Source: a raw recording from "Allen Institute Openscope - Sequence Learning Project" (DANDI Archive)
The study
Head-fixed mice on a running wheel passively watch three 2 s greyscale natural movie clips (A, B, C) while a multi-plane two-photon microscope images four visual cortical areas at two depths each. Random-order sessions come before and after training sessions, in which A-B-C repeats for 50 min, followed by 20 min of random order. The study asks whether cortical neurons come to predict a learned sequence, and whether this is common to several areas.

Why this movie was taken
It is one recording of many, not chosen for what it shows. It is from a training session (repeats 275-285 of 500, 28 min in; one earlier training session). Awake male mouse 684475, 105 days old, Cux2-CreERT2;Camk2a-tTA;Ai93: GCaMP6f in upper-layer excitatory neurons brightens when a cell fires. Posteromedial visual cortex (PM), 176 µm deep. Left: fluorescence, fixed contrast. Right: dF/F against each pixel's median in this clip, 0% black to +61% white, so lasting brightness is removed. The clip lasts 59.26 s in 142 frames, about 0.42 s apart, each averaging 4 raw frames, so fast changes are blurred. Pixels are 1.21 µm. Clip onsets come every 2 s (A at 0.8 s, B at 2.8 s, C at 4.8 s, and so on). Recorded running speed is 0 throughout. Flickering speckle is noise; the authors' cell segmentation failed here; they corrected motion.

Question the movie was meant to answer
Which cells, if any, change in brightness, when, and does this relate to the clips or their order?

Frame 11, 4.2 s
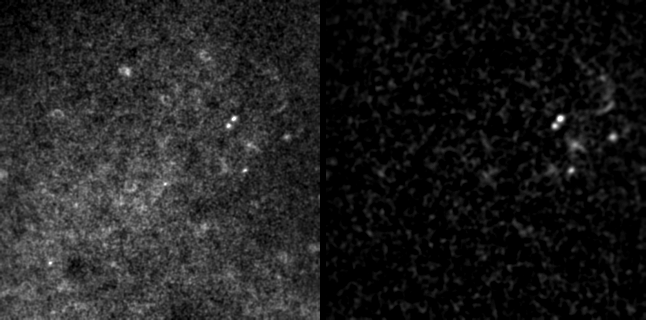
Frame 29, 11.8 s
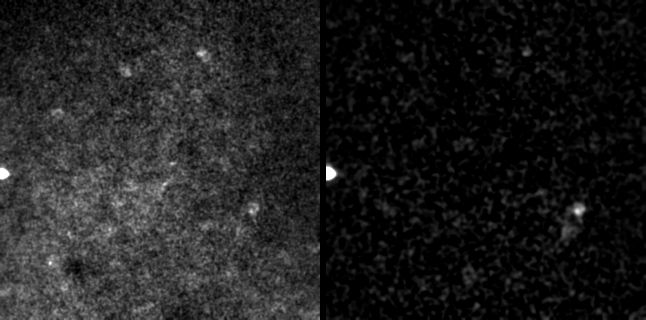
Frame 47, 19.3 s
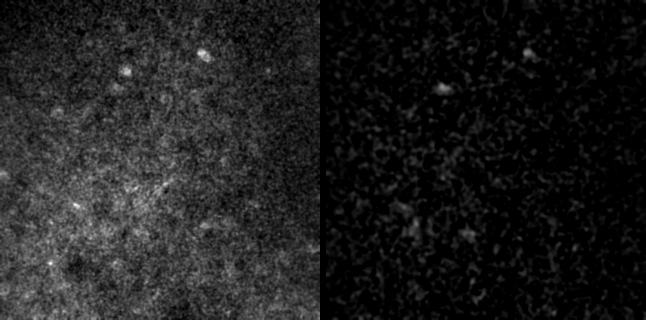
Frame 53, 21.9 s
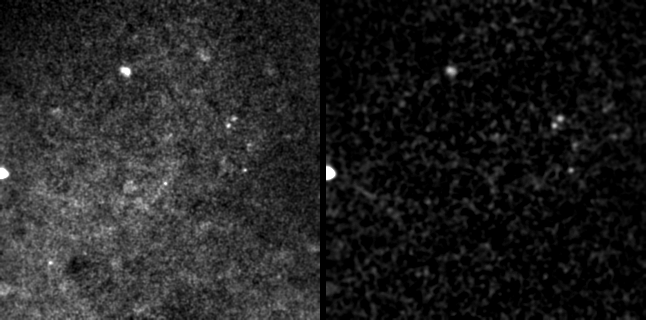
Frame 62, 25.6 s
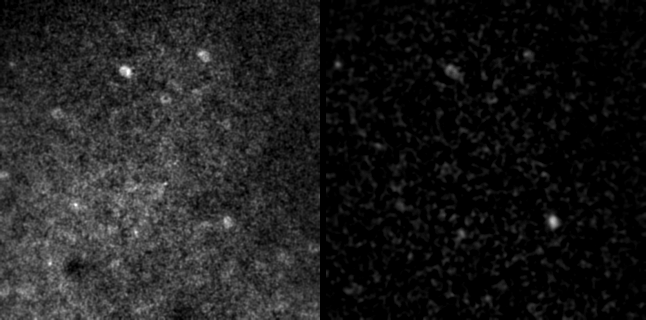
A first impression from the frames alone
A scattered set of fine processes fires as one unit in mid-B, with no soma in the plane. Seen: the same spots and strand brighten together in nine of ten B clips (4.2, 10.1, 16.4, 22.3, 28.2, 34.0, 40.3, 52.1, 58.0 s) and are nearly gone within one or two frames. No soma shares their time course: the soma beside them and the right-edge cell come later, at the B-C change. Known: compact spots in one plane can be vertical dendrites cut across, or axonal swellings, and thin processes clear calcium quickly. Inference: one off-plane neuron, or a few that share input, is driven by a scene in B. If the processes are axon, this could be a signal arriving from another layer or area, provided the driver labels that source, rather than output of this plane. The summary reports the same processes active in all five B clips of a later random-order recording, so B content is the simplest drive.

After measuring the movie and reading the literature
Scattered branches of one hidden neuron flash together
In one mouse, a group of separate bright spots and strands in the visual cortex lit up together at the same moment of one film clip in 21 of its 25 showings over three recording days, and is most simply explained, though not proven, as branches of a single nerve cell whose body lies outside the imaged slice.

In the posteromedial visual cortex of one awake mouse, a group of small spots and thin strands brightens together at one moment of clip B. The observation holds. Six regions drawn on the pieces follow one another at r = 0.83-0.95 while unrelated structures do not. In the main movie they respond in 9 of 10 B clips and in 0 of 20 A and C clips, about 1.4 s after B begins. The same pieces lie in two recordings three days earlier and later. In all, 21 of 25 B clips give a strong response, one is weak and three give none, while 0 of 65 other clips respond. Four of five B clips work in random order with the same latency, so the content of B is enough and learned prediction is not needed.

Could the processing have made this? Shifts are at most 0.2 pixel in event frames, and landmarks do not consistently change. Smoothing of about a pixel cannot link pieces tens of pixels apart. But averaging four raw frames hides lags below 0.4 s, and display clipping limits amplitude and size.

What are the pieces? I could not look for the cell body: there is no z-stack or second depth here. The best reading is one upper-layer neuron outside the plane, with its dendrites crossing it. The main support is a test within the 21 successful trials, where the stimulus is the same: the four spots still vary together in strength (r 0.65-0.85) and in timing (r 0.42-0.81), while a neighbouring soma that also prefers B does not vary with them. That soma was active in all four failed or weak trials. Each of the four spots takes part in 21 of 21 responses, the strand in 20, the fork in 18, the loop and edge strand in only 12, so unity is firm for the spots and weaker for faint pieces.

Some results went against a simple picture. A faint haze between the pieces could be the defocused soma, but it ranks first only in two of three movies by absolute rise and does not stand alone by relative rise; in the earliest movie it hardly follows the spots. Fork and strand covary less strongly. Two single-frame events seem confined to one piece. A loop of soma size at the top remains unidentified. An apparent trade-off with the neighbouring soma vanished under permutation.

The nearest paper that I opened, PMC6974354, finds mean r 0.92 among branches of one layer 5 neuron in a plane. PMC10192216 groups discontinuous dendrite pieces in this mouse line, and PMC8397750 shows brief film responses stable in time over weeks. The record reports nothing of this, and segmentation failed there. It is a clear new example of known behaviour, in one cell of one mouse.

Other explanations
(1) Two or a few neurons with shared input, ~0.09. For: 0.42 s frames hide small lags; fork and strand covary less. Against: trial-to-trial amplitude and timing covariation of the four spots, absent with the soma beside them.
(2) Axon from elsewhere, ~0.06 in all. For: compact spots. Against: tails, fork and compact layout within ~70 µm. The driver also labels upper-layer cells in other areas, so not excluded.
(3) Dendritic event without somatic firing, ~0.02; soma unseen, so not excluded.
(4) z-shift, distortion, display, <0.01: landmarks unchanged, 0 of 65 non-B clips.
(5) Learned-order prediction: not needed. 4 of 5 B clips in random order respond; latency means 1.35, 1.39, 1.38 s on the three days. A small effect of order on gain was not tested.

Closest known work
Nearest: PMC6974354 (passages opened; V1 layer 5): tuft branches of one neuron in one plane correlate at mean r 0.92, another neuron's branch 0.13, branch-specific events <3%. Same: disjoint co-active branches and correlation range. Differs: layer 5, sparse label, morphology known, gratings. Left as new: only that such a set is seen in an upper-layer PM plane, locked to one moment of a film clip on three days.
PMC10192216 (passages opened; OpenScope, same mouse line): treats spatially discontinuous dendrite pieces as one ROI, matched over days, and notes vertical dendrites crossing the plane. Differs: layer 1 planes.
PMC8397750 (passages opened; V1 L2/3): natural-movie responses are brief episodes (median 0.66 s), precise in time over weeks with variable gain. Differs: somata, V1.
PMC12121936 (passages opened): groups disconnected ROIs by correlation; method.
PMC10860604 and PMC8979587 (openings only): dendrites vs somata in pattern violation; branch-dependent calcium entry.

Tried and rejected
Trade-off with the neighbouring soma: peak amplitudes looked anticorrelated in two movies (-0.67, -0.94; 0.02 in the third), but over 25 B clips, permuted within session, r = -0.15, p = 0.48; latency vs soma r = 0.20, p = 0.39. Rejected.
Haze as firm evidence for the soma: my first null discs all lay on the left of the field; a whole-field grid weakened it (a check masked too many pixels in two movies and was repeated). Downgraded.
Branch-specific events: strand large at 24.0 s (random session), strand alone at 50.4 s and one spot alone at about 45 s (102 d). The first coincides with a separate soma-like object at (289,113); the other two are unresolved single frames that count against perfect unity. Not claimed as branch events.
In-plane ring soma touching the fork (251,149): far side r 0.23-0.44, not the source. Loop at (263,79), soma-sized, r 0.56-0.77: curled branch or faint cell, unresolved; if a soma, the 'no soma in the plane' statement would need changing.
Chance value over 90 clips not used, since B was chosen after viewing.

